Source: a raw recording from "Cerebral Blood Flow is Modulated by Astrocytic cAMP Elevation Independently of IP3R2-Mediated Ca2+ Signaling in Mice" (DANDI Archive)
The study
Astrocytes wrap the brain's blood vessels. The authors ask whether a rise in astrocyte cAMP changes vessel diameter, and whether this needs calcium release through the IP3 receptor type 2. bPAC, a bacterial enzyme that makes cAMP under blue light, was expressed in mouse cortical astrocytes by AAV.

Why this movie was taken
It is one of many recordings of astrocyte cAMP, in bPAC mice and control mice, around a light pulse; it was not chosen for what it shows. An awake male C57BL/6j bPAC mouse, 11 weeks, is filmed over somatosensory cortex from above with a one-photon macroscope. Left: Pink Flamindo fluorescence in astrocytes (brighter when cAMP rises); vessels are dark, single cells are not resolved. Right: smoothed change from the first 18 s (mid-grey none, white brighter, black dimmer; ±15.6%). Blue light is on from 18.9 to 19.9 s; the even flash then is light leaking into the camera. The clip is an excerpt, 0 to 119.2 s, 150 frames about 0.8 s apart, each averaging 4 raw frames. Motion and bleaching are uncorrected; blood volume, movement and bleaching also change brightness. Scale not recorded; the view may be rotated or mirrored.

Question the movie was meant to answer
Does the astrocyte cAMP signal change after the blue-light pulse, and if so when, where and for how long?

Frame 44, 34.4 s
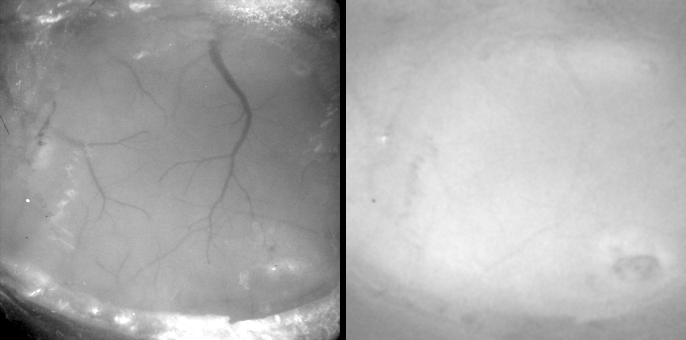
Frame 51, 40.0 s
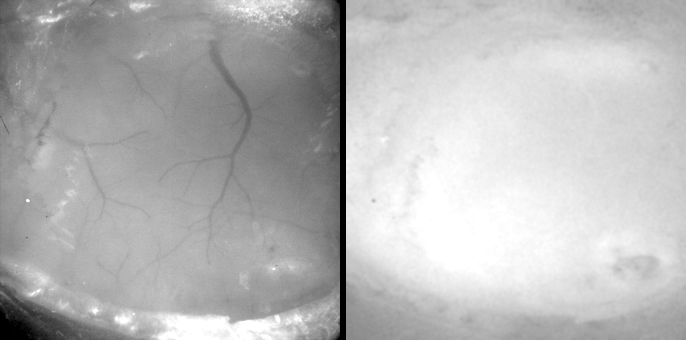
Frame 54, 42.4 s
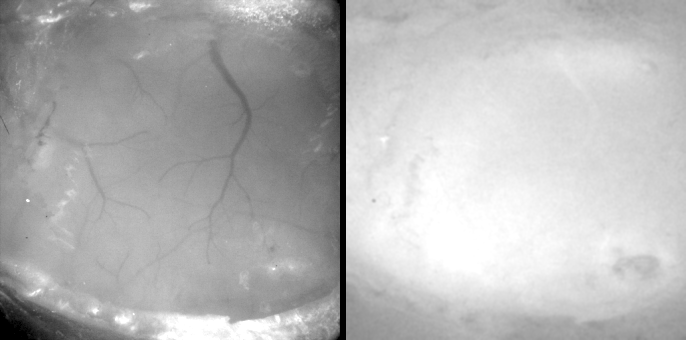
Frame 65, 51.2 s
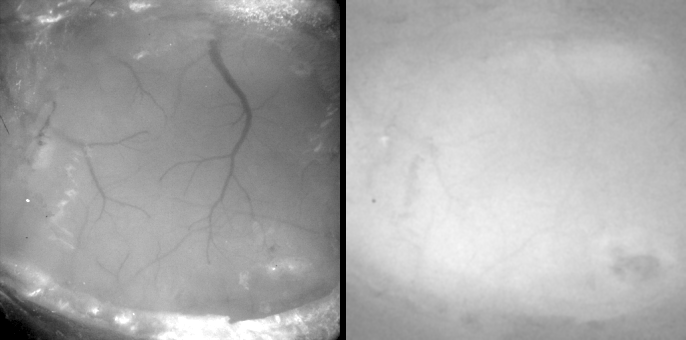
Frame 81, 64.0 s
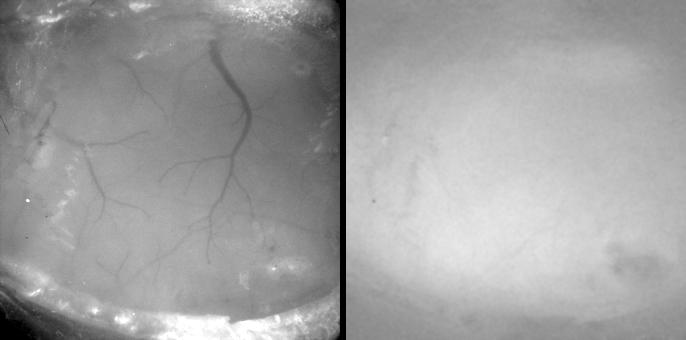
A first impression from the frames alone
The fall starts slowly and then speeds up, unlike a simple exponential decay. Seen, using the values in the notes: the signal stays near 11 to 13.5% to about 45 s, is still just under 10% at 64.0 s, then falls to 6% at 79.2 s, 3% at 93.6 s and about 1.3% at 104 s. The loss per second is greater after 64 s than from 51 to 64 s, although the signal is smaller. Part of this comes from a shared 1-point step at 64.8 s. Established: first-order clearance seen by a linear sensor would be fastest at the start. Inference: the shoulder suggests a saturated sensor hiding a higher cAMP peak, phosphodiesterase working near its maximum rate, continued bPAC output, or delayed phosphodiesterase activation through PKA. The visible plateau may therefore understate the true cAMP peak and its early fall.

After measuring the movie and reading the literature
Astrocyte cAMP signal plateaus, then falls nearly straight
After one blue flash the astrocyte cAMP signal in this mouse stays near its peak for about 25 seconds and then falls almost in a straight line instead of tailing off exponentially, which may mean the sensor or the clearing enzyme was near its limit, though neither was tested directly.

When bPAC is switched on for one second, astrocytes make a burst of cAMP that phosphodiesterases clear. With first-order clearance and a linear sensor, the signal should fall fastest at once and then tail off. It does not here. The cortical signal holds at about 12.4% from 24 to 44 s, then declines almost in a straight line to baseline near 119 s. Curvature to 84 or 95 s is significantly negative, also after removing fluctuations that covary with vessel contrast; exponentials added to the control trace give positive curvature in the same test. Averaging over pixels or frames cannot make exponentials concave. The shoulder is real in this movie, but the claimed speeding-up after 64 s is not: it comes from the small step at 63-65 s, and corrected slopes before and after are equal. The hump at 35-49 s is probably partly haemodynamic.

The other movies limit the claim. A concave shoulder appears in three of five bPAC recordings, two of four mice. The other two recordings are near-linear. A fixed-baseline exponential fits poorly in all five. The one control movie has no response.

Each movie contains an accidental light series, because the blue leak is uneven. In the main movie a twofold rise in leak barely changes plateau height (10.2-12.6%) but moves half-decay from 66 to 87 s. All five movies show later half-decay at higher leak. However, leak follows vertical position. After controlling for position the link survives in both recordings of this mouse (0.69, 0.49) and disappears in the three other mice (-0.08, 0.08, 0.13). It is therefore not established as a general dose effect.

A saturated sensor fits best in three of five recordings at every drift tried; in the other two, zero-order clearance is as good or better at most drifts. The saturated model still predicts some early fall in the main movie where none is seen, and too little early fall in 242 and most of 237 and 239. The fitted dose relation is steeper than proportional. Sensor saturation (about 40%), phosphodiesterase at its maximal rate (about 25%) and slow blood changes (about 15%) remain open. No calibration, pulse-energy series or inhibitor can decide here.

The source paper could not be read; the record does not mention this. Plateaus and prolonged recovery after saturating bPAC pulses are known in cell lines (PMC13360413), and light-dependent duration of Pink Flamindo signals in HeLa cells (PMC5544736). This is an ordinary kind of effect in a new setting. The caution that follows is modest: plateau height in such recordings should not be read as cAMP concentration without calibration.

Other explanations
1. Phosphodiesterase near maximal rate (zero-order), about 25% as main cause, possibly combined with saturation. For: near-linear falls in 237 and 239, early ratios in 242, 237 and 239. Against: in 243 it fits worse (0.69-0.72) and predicts an early ratio of 0.77-0.83 where 1.00-1.03 is seen. My earlier thought that coinciding early curves rule it out is wrong: it predicts only a 0.04-0.06 spread between quintiles in 243.
2. Blood volume and state changes, about 15% as main cause of the shoulder; a certain contributor to bumps. For: anticorrelation with vessel contrast in all 5 bPAC movies (-0.56 to -0.76); hump at 35-49 s; even the saturated model leaves the flat start unexplained. Against: concavity in 243 and 224 survives regression. The proxy is weak for parenchymal blood volume.
3. bPAC active after light-off, about 5% alone. PMC8522238 reports a 10 s current half-decay after bPAC(wt) pulses in neurons, short against the 25 s shoulder.
4. Delayed PKA-driven phosphodiesterase activation, about 10%; untested.
5. Bleaching, drift or blue photoswitching of the red protein, about 5%: the one control movie shows no plateau and drift of opposite spatial sign; its indicator level is unknown.
6. For the leak-duration link only: position-dependent optics, window or expression. Cannot be excluded in 239, 224 and 237, where the link vanishes after position control; in 237 rows it is negative (median -0.45).

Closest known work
Nearest: PMC13360413 (opened, passages): HEK293T cells, bPAC-F198Y with an Epac FRET sensor; response plateaus with light intensity, and saturating pulses give a distinct plateau and extended recovery (about 400 s). Same: plateau and long recovery after strong light. Differs: cell line, other sensor; the intensity plateau is attributed to cAMP production. Left as new: only the non-exponential shape in awake cortical astrocytes, and in one mouse its position-controlled covariation with light leak.
PMC5544736 (opened, passages): Pink Flamindo with bPAC in HeLa cells; peak amplitude AND duration depend on blue-light duration; Kd 7.2 uM; +55.5% in astrocytes in vivo with forskolin/IBMX. Differs: no decay-shape analysis, no bPAC in vivo.
PMC8522238 (opened, passages): in neurons, longer pulses to PACmn give larger, longer cAMP-gated currents; bPAC half-decay 10 s.
PMC3831346 (opened, passages): striatal neurons; long cAMP transients after forskolin pulses, scaled to biosensor saturation; PDE inhibition prolongs them.
PMC6981284 (opened, passages): Pink Flamindo in cortical astrocytes in vivo with noradrenaline axon stimulation; no bPAC decay seen.
PMC4596023 (opened, passages): converts Epac signal with the Hill equation. PMC4298566 and PMC8760681 (opened): nothing on decay shape found. PMC3169605 (abstract only): PDE Km shapes cAMP control.

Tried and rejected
Single exponential, zero offset: poor in all 5 bPAC movies (rms 0.9-2.6 from 24 s); free-offset fits mostly run to effectively straight lines. The break at 64 s: vanishes after vessel regression. Plateau as display clipping: rejected. Motion: at most 0.05 px. Global drift as cause of the duration gradient: opposite spatial sign in the control movie. Plateau height as cause of longer duration: partial correlation given leak about 0.06 in 243, but 0.40 in 239 and 0.95 in 237. Leak-duration link as a general dose effect: not kept, because it fails position control in 3 of 4 mice. Coincidence of early normalised curves as proof against zero-order: withdrawn. A check failed on syntax and was rerun as a check.

